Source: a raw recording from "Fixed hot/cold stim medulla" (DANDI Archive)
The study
Live larval zebrafish were imaged by two-photon microscopy while the water flowing past them was warmed and cooled, to ask how medulla neurons represent hot and cold.

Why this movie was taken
It is one of many recordings; hindbrain planes were recorded one after another, each during its own run of the same temperature sequence. This is plane index 5 of fish 76 (5 days post fertilisation, nac -/-; Elavl3-H2B:GCaMP6s), aimed at the medulla; neighbouring regions may be included. The single grey panel shows a nuclear calcium indicator: each small spot is a neuron's nucleus, brighter when it is active. Clip 0-1068 s, 171 frames, each a 6.3 s average of 15 raw frames, so faster changes are blurred; pixel 0.893 µm. Approximate water temperature: 24.8 °C at start; cooled to 19.1 (29-78 s); 24.8 by 103 s; warmed in steps to 33.4 (135-224 s); cooled to 18.7 (319-419 s); 24.8 by 543 s; warmed to 32.0 (627-663 s); cooled to 25.8 (734-808 s), then 18.6 (867-924 s); warmed to 28.4 (971-1007 s); 25.3 by 1051 s; 29.6 at end. Light smoothing, fixed contrast; no motion or bleaching correction. Photon noise causes speckle; focus may drift; the picture may be rotated or mirrored.

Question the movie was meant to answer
Does nuclear calcium fluorescence change with water temperature, and if so where and when?

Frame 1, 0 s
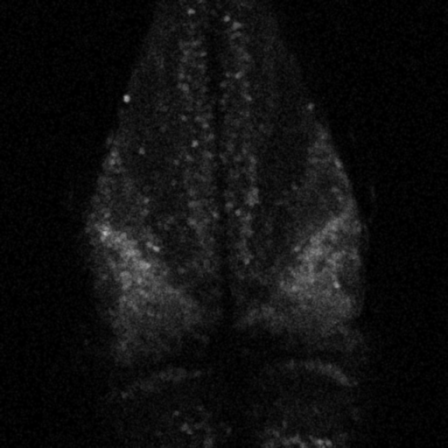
This is the hindbrain of a live larval zebrafish, whose medulla helps turn temperature signals into changes in swimming. In other larval work, skin thermosensory endings of trigeminal and spinal sensory neurons relay heating and cooling to hindbrain neurons, some of which follow temperature level and others its change. The nuclear GCaMP6s reports spiking indirectly, as calcium reaching each nucleus, and rises and decays over seconds. The coming temperature sequence tests which neurons prefer hot or cold, and whether they respond to both repeats.

The tissue tapers toward what is probably the spinal cord. Neurons line up in columns on either side of the dark midline, and the darker zones beside them are probably neuropil, where axons and dendrites meet but few nuclei lie. Dense, oblique bands of nuclei at the broad end are probably cerebellar granule cells or adjoining dorsal hindbrain, with midbrain perhaps beyond the gap.

At 24.8 °C, before the first cooling, most medullary nuclei are dim, with a few brighter ones scattered in the columns and at the lateral edge. That fits sparse ongoing activity, but one frame cannot separate activity from indicator expression or cell packing, so the bright bands need not be more active. This is the baseline for later comparison.

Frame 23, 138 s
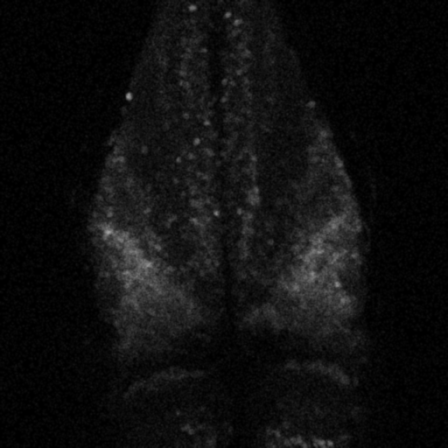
Cooling probably recruits a broad set of medullary neurons, on both sides. With the water still near baseline, or early in the cooling (25-44 s), the columns barely change; at 69 s, near the cold trough, many nuclei along both columns brighten together, as do nuclei in the lateral bands. By 94 s, during rewarming, most have dimmed again. This transient fits neurons driven by cold level or by falling temperature, which one cooling cannot separate, or activity linked to swimming or arousal.

Focus is a serious alternative: at 69 s nuclei look crisper and a new cluster flanks the midbrain midline, so the plane may have shifted. Cold can also alter GCaMP brightness and calcium clearance, although the isolated bright cell at the lateral edge does not brighten in step.

At 138 s, warming has only just begun, and the columns are again near baseline, with a few scattered nuclei differing. No hot response can be judged yet; the next cooling will test repeatability.

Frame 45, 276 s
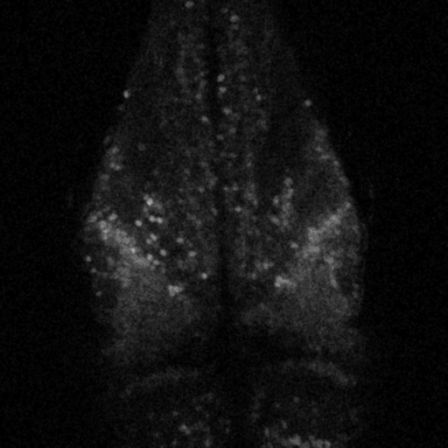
Warming probably recruits a distinct set of hindbrain neurons on both sides, between the medial columns and the oblique bands. A few nuclei brighten there by 163 s, more by 182 s, and the groups are fullest and brightest around 232 s, just after warming ends. Paired clusters at the inner ends of the bands also emerge, and one side's lateral edge gains bright nuclei. Many remain bright at 276 s, with the water probably still hot and cooling not yet begun. That outlasts the seconds-long indicator decay, favouring a sustained heat-level signal over a pure warming-rate signal, though slight fading from 232 s allows some adaptation. Sustained arousal remains possible.

The plane has probably moved too: the bands look narrower, and several column nuclei have vanished while others appeared. Drift could therefore reveal some of these cells, so their dimming during cooling is the key test. The darker zones are not all neuropil, as I suggested; some hold neurons that were dim or out of focus.

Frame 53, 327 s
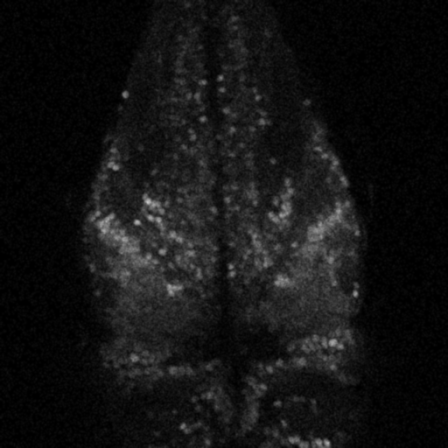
The hot-period neurons on both sides stay bright through the remaining hot period. The paired clusters at the inner ends of the oblique bands hardly change, consistent with sustained heat-level drive, though high baseline fluorescence could look the same. By 327 s cooling has run for only about 8 s, too short for nuclear calcium to clear, so their dimming is still untested.

The largest change is probably tissue moving through the focal plane. From 302 s, before cooling starts, nuclei appear beside the midbrain midline, then in rows along the midbrain-hindbrain border, resolving further by 327 s. Whole rows of packed nuclei emerging where none were resolved fits a tilt or depth shift better than new firing, although late heat or arousal activity could contribute. Medullary columns and the groups beside the bands also gain nuclei by 320-327 s, so an early cooling response cannot be separated from this shift.

The midline cluster seen at 69 s in cold water now returns in hot water. Depth change therefore probably contributed to the picture at 69 s, but it does not show that the medullary brightening in the cold was focus alone.

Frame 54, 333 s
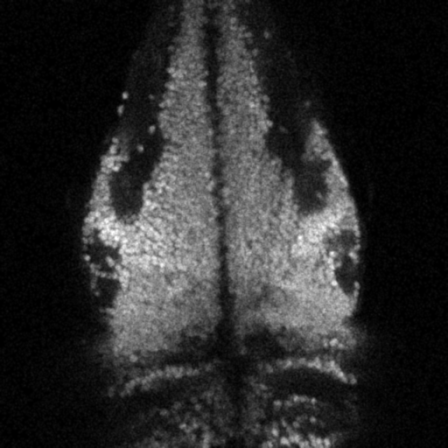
Nearly all neurons in view load with calcium at once: within one 6 s frame, dim nuclei along both columns and through the broad end become uniformly bright, about two and a half to five times their level before. This is too widespread for a cold-selective code, with cooling only about 14 s old and the water still near 30 °C. It looks like a seizure-like discharge or spreading depolarization, in which neurons fire or depolarize together; in mice, hyperthermic seizures can be followed by spreading depolarization, mostly in seizure-prone mutants (PMC10445687). A vigorous escape or struggle is possible but would probably recruit fewer cells. Averaging hides where it began.

The dark lateral zones stay unlit and sharply bounded, as expected for neuropil with a nuclear reporter. The midbrain is not spared: the border rows and deeper midbrain nuclei rise roughly two- to threefold in the same frame. The isolated edge cell changes far less than its neighbours and the hindbrain outline holds, which argues against gain or focus alone, despite some shift at the border.

The cells flanking the midbrain midline, which appeared at 302-327 s, gain only about a third while other nuclei multiply, so their emergence was more likely a depth shift than build-up to this event. The hot groups are now submerged, so their dimming cannot be tested.

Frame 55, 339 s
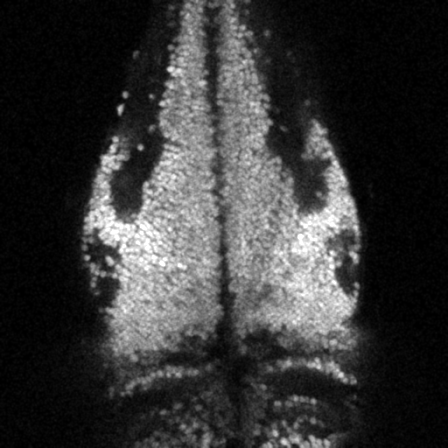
The calcium load is still building, and it seems to be sweeping toward the spinal cord. Almost all nuclei along both columns and through the broad end brighten further, but most in the columns near the cord, by about three quarters, against about half at mid-medulla and in the broad end and under a third in the oblique bands, which remain the brightest cells. By 333 s midbrain nuclei had already made about 80% of their rise to the present level, the bands and broad end about two thirds, and neurons nearest the cord only about 40%. That gradient fits a wave entering from the midbrain side and crossing the field within seconds, as in a propagating seizure or spreading depolarization, although slower loading of the caudal cells would look similar.

The continued rise also includes the lag as calcium enters the nucleus and binds GCaMP6s, and averaging if the 333 s frame began before onset. Individual nuclei are crisper, probably because their signal now stands out better or the fish moved less. The neuropil edges and hindbrain outline hold, so a large focus shift is unlikely.

Midbrain neurons across the border add only a little more, probably because they filled earlier. The water is still around 29 °C, so this is not evidence of cold coding; how fast the nuclei clear will help separate a brief discharge from prolonged depolarization.

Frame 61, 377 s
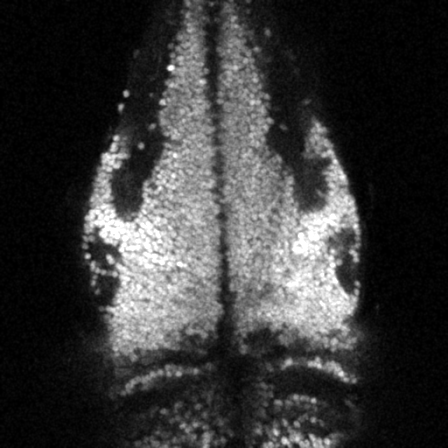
The neurons are failing to clear their calcium. About 45 s after the surge, nuclei along both columns and through the broad end remain loaded, with a fall of only about an eighth in the columns nearest the spinal cord. A brief burst or escape should have decayed within seconds to tens of seconds, so this plateau favours prolonged depolarization, as in spreading depolarization, or very sustained seizure-like firing. Struggling pumps or calcium overload from heat injury could also hold calcium high; recovery would argue against lasting damage.

The two ends of the brain are diverging. While the cord end fades, the groups at the inner ends of the oblique bands, the packed broad end and the midbrain nuclei all gain about 10-20%, and the bands a little less. Those cells may still take in calcium or clear it more slowly. Cooling itself may also slow extrusion or brighten GCaMP: in a neighbouring plane of this fish, recorded without a surge, fluorescence rises by about an eighth over the same cooling.

The water has fallen to roughly 24 °C without releasing the plateau, so the nuclei are not simply tracking temperature. The neuropil borders hold, arguing against large drift.

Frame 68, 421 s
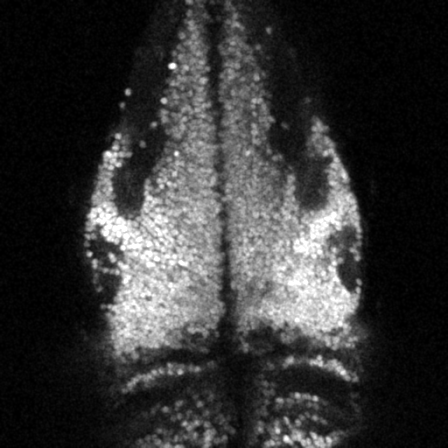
The medullary neurons are beginning to clear their calcium, slowly and unevenly, starting toward the spinal cord. Both columns fade there gradually over about 45 s, more on one side, and single nuclei regain contrast as some dim before their neighbours. The broad end stays loaded, and the groups at the inner ends of the oblique bands have stopped gaining and may be slightly dimmer.

This graded release suggests that membrane potential and pumping are recovering cell by cell, which argues against permanent heat injury in the columns, though they remain far above baseline. Recovery while the water nears its coldest is notable, because cold should slow calcium extrusion; alternatively, cooling may help by ending heat-driven firing. Stragglers, including a strip along the lateral part of one column, could be residual load, continued firing or cold-driven activity, so cold coding still cannot be read. The isolated edge cell and midbrain nuclei stay bright, so bleaching or a large focus shift is an unlikely cause.

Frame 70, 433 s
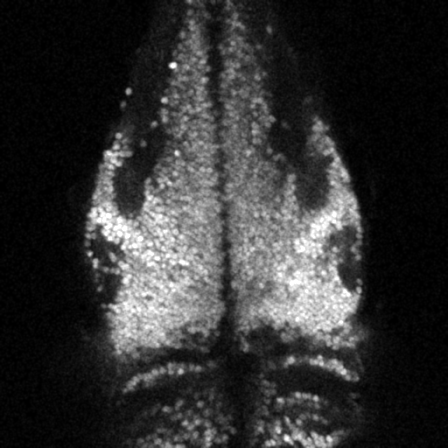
The hindbrain neurons keep clearing calcium slowly, and the release now reaches further from the spinal cord toward the broad end. Over these 12 s, nuclei flanking the midline in the middle of the medulla dim in each frame, on both sides, by about an eighth. The lateral bands stay brightest but are already fading nearly as fast, by about a tenth, so the heaviest signal does not mark the slowest recovery. The packed broad end and the groups at the inner ends of the bands lag, losing only a few percent, and midbrain nuclei have not begun to fall. The lateral strip in one column also weakens, which favours residual load there over growing cold-driven firing.

The water has only just settled at its cold hold near 18.7 °C, so this fading began during cooling and owes nothing to warming. It looks like continued recovery from the surge. The lagging neurons may have taken up more calcium, still be firing, or be depolarized longer. The border rows hold nearly steady, so drift or bleaching alone is unlikely. Any cold-driven activity remains hidden beneath this decay.

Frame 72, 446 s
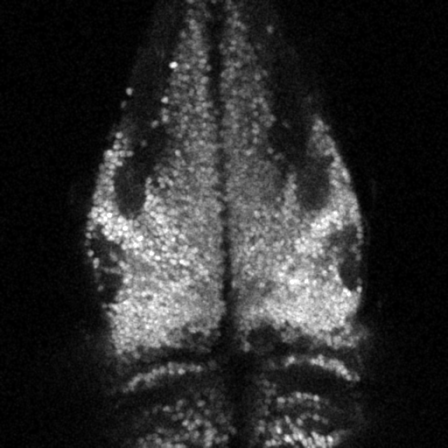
The hindbrain neurons keep extruding calcium, and cells that filled together are now separating by how fast they clear. Nuclei flanking the midline in the middle of the medulla dim by nearly a fifth on both sides over these 13 s, and the oblique bands almost as much, while the broad end loses less than a tenth. Around them, single nuclei stand out again from faded neighbours. On one side, a paler zone opens between the group beside the oblique band and the broad end, so that group is re-emerging as a distinct population.

These groups were bright in the earlier hot period, yet they remain bright with the water held near 18.6 °C. That cannot be heat drive, so it is more likely residual load, slower clearance, continued firing or high reporter expression.

The water is steady in the cold, so this decline is pumps still working through the surge rather than any response to changing temperature. The border rows hold nearly steady, so bleaching is unlikely, although some midbrain nuclei on one side look slightly dimmer, which may be a small focus shift.

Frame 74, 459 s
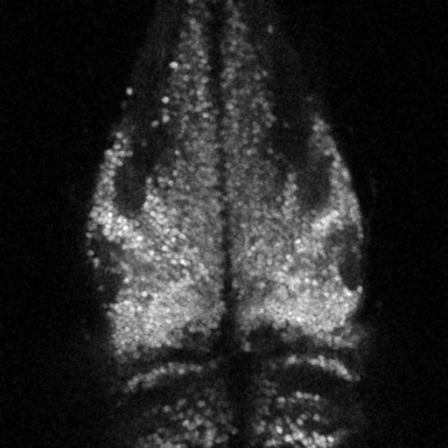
The slow recovery is now general across the hindbrain. Over these 13 s the oblique bands and mid-medullary columns each lose about a fifth of their signal on both sides, the groups beside the bands about a sixth, and paler zones widen between them and the broad end, which loses only about an eighth and stays the most loaded. The bands began to fade around 420 s, not now, and although they were the brightest cells they are falling as fast as the columns. Calcium load alone therefore does not set the order. The slower broad end may have been depolarized later or longer, or its dense packing may slow the clearing of ions from the spaces between cells.

In the columns, scattered nuclei now stand out from dimmer neighbours, so the uniform flood is giving way to cell-to-cell differences. These may be slower clearers, resumed activity or simply stronger expression.

The water is still held near 18.6 °C, so temperature is not driving the change. A small depth shift may exaggerate it: between 452 and 459 s one bright cell at a column's edge fades and some midbrain nuclei change sharpness, although the border rows largely hold.

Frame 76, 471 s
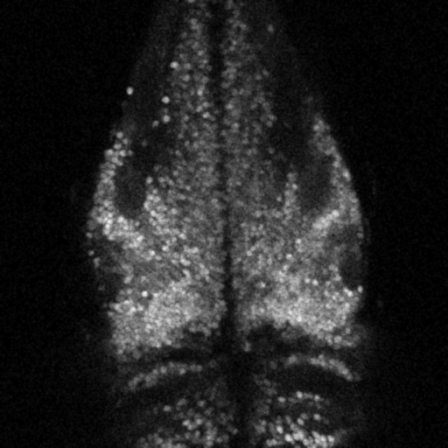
The packed neurons at the broad end keep letting go of their calcium, but more slowly than the rest. Over these 12 s these probable granule cells lose about an eighth of their signal on both sides, most visibly next to the midline and in the lateral part of one side. The oblique bands lose about a fifth and the columns nearest the cord about a sixth; those columns are still roughly twice their level before the surge, so they are not yet at rest. The broad end's delay therefore continues. Dense packing could explain it, if potassium released during the discharge lingers between cells and keeps them depolarized, but this movie cannot measure that.

A few single nuclei within the broad end stay bright as their neighbours fade, so they are probably slower clearers, still-firing cells or strong expressers. The water remains at its cold hold near 18.6 °C, so this recovery proceeds without any warming. Midbrain nuclei have now joined the decline, and weaker border rows allow a small focus contribution.

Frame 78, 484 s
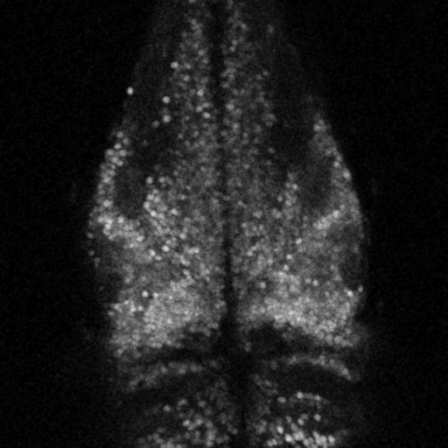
The hindbrain neurons are still recovering, and the uniform flood is breaking up into individual cells. Over these 13 s the shared glow between nuclei sinks along both midline flanks, across the middle of the medulla and in the broad end, each losing roughly a sixth, while scattered nuclei stay bright, especially in the group between the column and the oblique band on one side. These are probably slow clearers, neurons firing again or strong expressers. Their brightness at about 18.5 °C does not suggest heat drive.

Clearance has now lasted about a minute since the plateau broke, far longer than the indicator's own seconds-scale decay, so the neurons' slow return of membrane potential and ion balance probably sets the pace, with the cold perhaps slowing their pumps further. The water has not yet begun to rewarm, so no warming response can be judged. The columns nearest the spinal cord lose about an eighth. The column landmarks hold position, but weaker border rows allow some focus change there.

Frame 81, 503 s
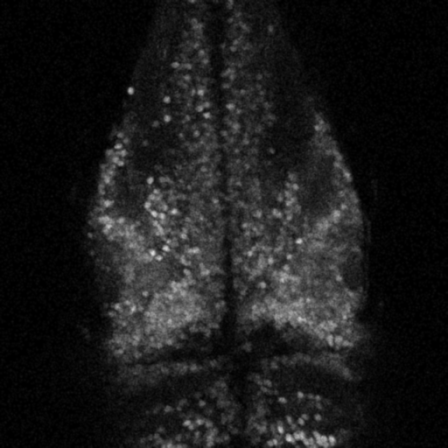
The hindbrain neurons keep unloading calcium, and the late-clearing broad end now accounts for much of the change. Over these 19 s its packed, probable granule cells lose about a quarter of their signal and both oblique bands about a fifth, leaving the broad end only modestly brighter than the middle of the medulla. The columns nearest the spinal cord have less left to lose.

The groups between the columns and the bands now stand out as individual nuclei on both sides, because many cells there hold their signal while neighbours fade. One nucleus beside an oblique band brightens slightly against the trend, possibly firing again, but one cell is not a temperature response. The water left its cold hold only about 5 s ago and is still near 19 °C, so nothing here can be credited to warming.

Some of the loss is probably a depth shift: the border rows blur and a few bright lateral nuclei at the broad end vanish.

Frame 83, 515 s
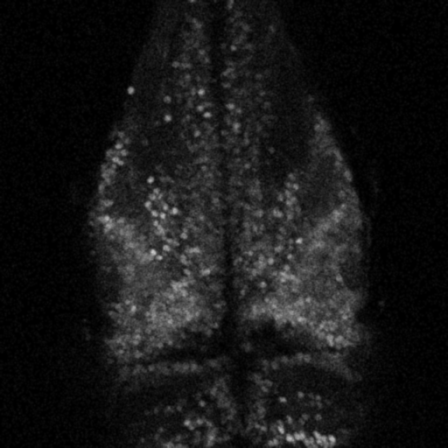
The hindbrain neurons are still clearing calcium, and the pace has picked up slightly as the water begins to rewarm. Over these 12 s, with the water rising from about 19 to 21 °C, the midline flanks, the middle of the medulla and midbrain nuclei each lose more than a fifth, somewhat faster than during the cold hold; the broad end and the bands change pace little. Warmer pumps, a reversal of cold's direct effect on GCaMP, or a depth shift could each do this.

Many nuclei in the groups between the columns and bands hold their signal, so they stand out more sharply. Such steady cells are more likely slow clearers or strong expressers than newly active neurons, because few if any gain signal. The nucleus beside the oblique band that seemed to rise at 503 s does not keep rising, which weakens the idea that it was firing again.

No group brightens with warming. Part of the dimming may be a small depth shift: the isolated edge cell also weakens, while one border row sharpens. Recovery therefore continues, but its exact size is uncertain here.

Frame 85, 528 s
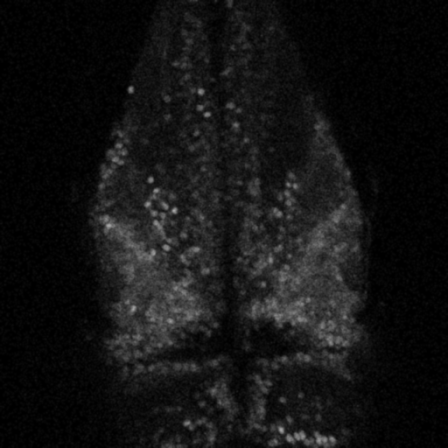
The medullary neurons shed calcium fastest now, as rewarming gets under way. Over these 13 s, with the water rising from about 21 to 22.6 °C, the columns lose a quarter to a third of their signal, midbrain nuclei over a quarter, the broad end a fifth and the bands somewhat less, reversing the recent order between columns and broad end. Two bright nuclei lateral to one column fade, as do a pair at the inner end of one oblique band and the nucleus beside the opposite band, while several near the midline hold. If the fading cells stayed in plane, they were slow clearers or still firing, not simply strong expressers.

Warming may speed the pumps, withdraw cold drive, or undo cold's direct brightening of GCaMP; a neighbouring plane of this fish that had no surge also dims, by about a tenth, over the same seconds. A depth shift contributes as well: scattered midbrain nuclei vanish while cells flanking the midbrain midline become clearer. The late part of recovery therefore cannot be measured cleanly here, and no neurons clearly switch on with warming.

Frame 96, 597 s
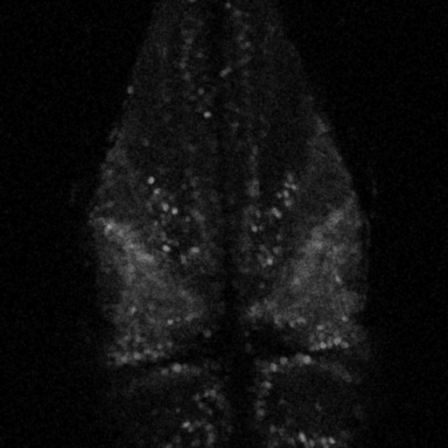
The hindbrain neurons are settling toward a low resting state, but tissue movement now probably accounts for much of the change. The largest step comes between 528 and 540 s, as rewarming ends, when the cluster at one lateral edge and many nuclei in the medullary columns fade together. The broad end and midline flanks then dim slowly to 597 s, which fits the tail of calcium clearance after the surge.

Over the same period, nuclei in the border rows become larger and crisper, while the packed clusters flanking the midbrain midline thin to single rows. Cells resolving in one place as they vanish in another point to a gradual depth shift, so further recovery cannot be measured and the lost nuclei need not be silent.

Several nuclei in the groups between the columns and the oblique bands persist on both sides with the water back near 25 °C. Before the first heat, at the same temperature, few nuclei stood out there, and on one side their contrast is now two to three times higher. Unless the plane has shifted, fixed reporter expression cannot be the whole reason; lingering calcium or continued firing after the heat and surge is more likely. No population brightens convincingly over this interval.

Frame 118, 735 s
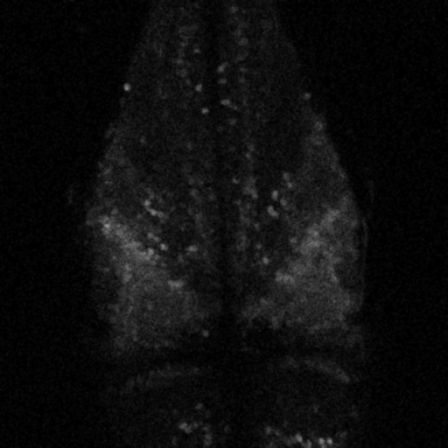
The second warming probably re-engages a small pair of heat-responsive hindbrain groups. Compact patches of nuclei at the inner ends of the oblique bands, indistinct at 641 s, emerge on both sides by 666 s, as warming ends, and grow clearer through the hold to 735 s. Similar pairs emerged in the first heat, so this may be a repeatable, sustained heat-level signal.

Depth shift remains a strong rival. The border rows were already fading by 622 s, before warming, and are nearly gone by 666 s, while column nuclei near the midline appear and the edge cell brightens. The plane has changed less since then, so dimming of the patches during cooling, now just starting, is the key test.

The groups between the columns and bands, which lit in the first heat and stayed bright after it, do not gain with this warming; several of their nuclei vanish. Either they were still loaded from before or they are leaving the plane.

No hindbrain-wide surge recurs here; this heat was milder and shorter.

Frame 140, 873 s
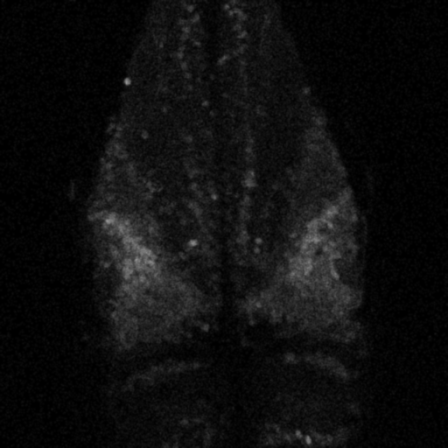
The inner-end groups of the oblique bands lose their signal as the water cools, as expected of heat-level neurons. Both patches hold through 779 s, with the water near 28 °C, weaken together by 804 s and are indistinct by 829 s at about 25 °C. With their appearance in warming, this makes a symmetric on-off pair and strengthens the heat-responsive interpretation.

The test is not clean. Nuclei between columns and bands, which earlier stayed bright without heat, also vanish, one side by about 785 s and the other by 829 s. At 804 s border and midbrain nuclei change, and by 873 s the tissue has slid slightly toward the spinal cord, so a depth shift probably contributes.

The outer bands brighten gradually during this cooling, by nearly a fifth at 804 s, and hold that level to 873 s. The broad end gains about as much, so reporter brightening or slower calcium clearance in cooler water, or a shared shift, could explain it as well as cold-driven granule cells. A few nuclei near the midline fade and return by 848 s, perhaps individual firing. The colder step has only just begun at 873 s, so cold responses remain largely untested.

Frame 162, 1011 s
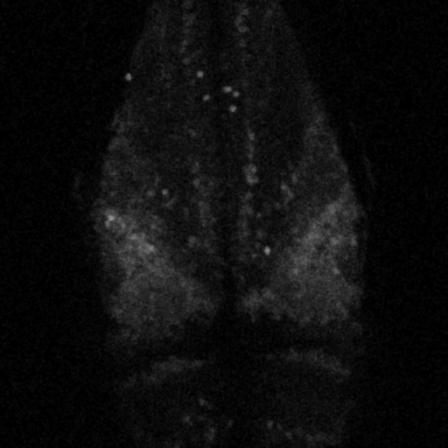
Cooling probably recruits granule-like neurons in the outer oblique bands, in the clearest cold-linked response so far and a repeat of the one at 69 s. Nuclei in both bands brighten by 898 s and stand out individually by 917 s, when the bands are about a fifth brighter. Some stay bright through the cold hold to 967 s, then the bands dim sharply by 986 s, about 15 s into rewarming. Border rows change by less than a tenth, so focus alone is unlikely. This fits cold-level drive with some fading, though arousal is possible. Cold could also brighten GCaMP: the broad end, columns and midbrain rise and fall too, mostly by less, so part of the change is shared.

Small groups near the midline also light by 917 s, hold through the cold and are gone by 999 s.

Nearer the cord, a small cluster of neurons flashes on and off together. Two nuclei light by 917 s; several join at 929 and 955 s in the cold, and again at 992 and 1005-1011 s during rewarming, with quiet frames between. Such shared, intermittent bursts fit swimming-related firing better than temperature level. Midbrain nuclei have changed by 1011 s, but a steady depth shift would not switch the cluster repeatedly.

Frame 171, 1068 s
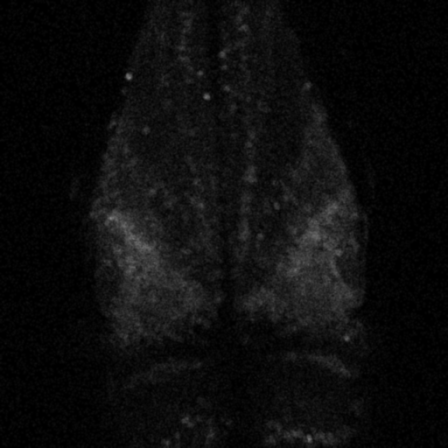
The small cluster of medullary neurons near the cord falls quiet after warming ends, then fires together once more. The nuclei closest to the midline weaken by 1018 s; two beside the column hold longer and are faint by 1043 s. One is bright again at 1049 s, near 25 °C, and at 1061 s most of the cluster lights at once on both sides of the midline, fading unevenly by 1068 s. This last burst falls early in the final warming, but the same cells also fired in cold water, so neither heat nor cold is required. Shared bursts lasting a frame or two fit neurons tied to swimming or arousal, though tail movement was not seen here.

A bright nucleus inside one oblique band is gone by 1030 s, while midbrain landmarks are less steady: their pattern shifted around 1011 s and has mostly returned by 1043 s. A lateral-edge nucleus also emerges late, so some single-cell changes may be depth.

The outer bands remain visible without a distinct step, and the inner-end patches do not clearly re-form in the final warming, perhaps too brief or out of plane. Their heat response therefore remains plausible but unconfirmed, and the outer-band cold response remains partly shared with the rest of the field.

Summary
In larval zebrafish, skin thermosensory neurons are known to relay heating and cooling to hindbrain neurons that adjust swimming. Here nuclear GCaMP6s followed those hindbrain neurons. Medullary columns and outer-band neurons brightened in cold water by 69-78 s, partly confounded by focus. Neurons between the columns and bands brightened on both sides from about 160 s and stayed bright through the first heat. At 333 s, about 14 s into cooling from the hottest water, nearly all hindbrain nuclei, and midbrain nuclei too, filled with calcium. The filling was most advanced in the midbrain and least near the cord, as if a wave swept toward the cord within seconds; seizure-like firing or spreading depolarization is probable. The load plateaued until about 420 s, began to clear near the cord, and cleared last in the broad end and midbrain (half cleared by about 470-495 s). This happened mostly while the water was held near 18.5 °C, and quickened in the columns on rewarming after 498 s. Inner-end patches emerged by 666 s in the milder second heat and were gone by 829 s. Outer bands brightened again in cold (898-967 s) and dimmed by 986 s. From 917 s a cord-side cluster flashed together in cold and warm water alike. By 1068 s most regions were at or below their starting brightness, so the load had cleared, but normal function is not shown.

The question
Partly. Fluorescence changes during the temperature sequence, but temperature is not cleanly isolated as the cause. The best heat candidates are the inner-end patches, seen on both sides from 666 to 779 s and indistinct by 829 s, and the groups between columns and bands, which lit in the first heat. In a neighbouring plane of the same fish, recorded without a surge, groups in that place light in both heats and dim in between. The best cold candidates are outer-band neurons, up about a fifth to a quarter at 75 s and again at 917 s; the same bands brighten in all three cold periods in the neighbouring plane, but the broad end rises too, by about half as much here. The surge is not graded temperature coding: it outlasted the heat. It did not recur here, but another plane of this fish surged in both hot holds (near 239 and 716 s), midbrain first, so heat probably promotes it. Two other planes of this fish and two other fish showed nothing comparable. Depth shifts, swimming or arousal, and direct temperature effects on GCaMP remain alternatives; the tissue also slid sideways over about 4 µm, following temperature with roughly a minute's lag.

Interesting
1. Brain-wide surge (333-377 s). Strong heat may push the network into seizure-like firing or spreading depolarization. I am confident that calcium rose widely and fairly confident that the cord end filled last, but unsure of the mechanism. Faster imaging with voltage or extracellular potassium recording, across graded heat peaks in several fish, would test it.

2. Ordered recovery (421-528 s). Columns near the cord cleared first, then the oblique bands although they were brightest, then the packed broad end. Load alone therefore does not explain the order; retained potassium among dense cells or longer depolarization might. The order is fairly clear until about 500 s, but rewarming and drift blur the end. Volumetric imaging with a calcium-insensitive nuclear marker, plus potassium measurement, would separate these causes.

3. Nuclei between columns and bands that stay bright at 528-597 s without heat, although few stood out there at the same temperature before the first heat. They could hold residual calcium, keep firing after the surge, or have drifted into the plane; confidence is low. A co-expressed reference marker, silencing of firing with tail movement blocked, and cell-type labelling would distinguish them.

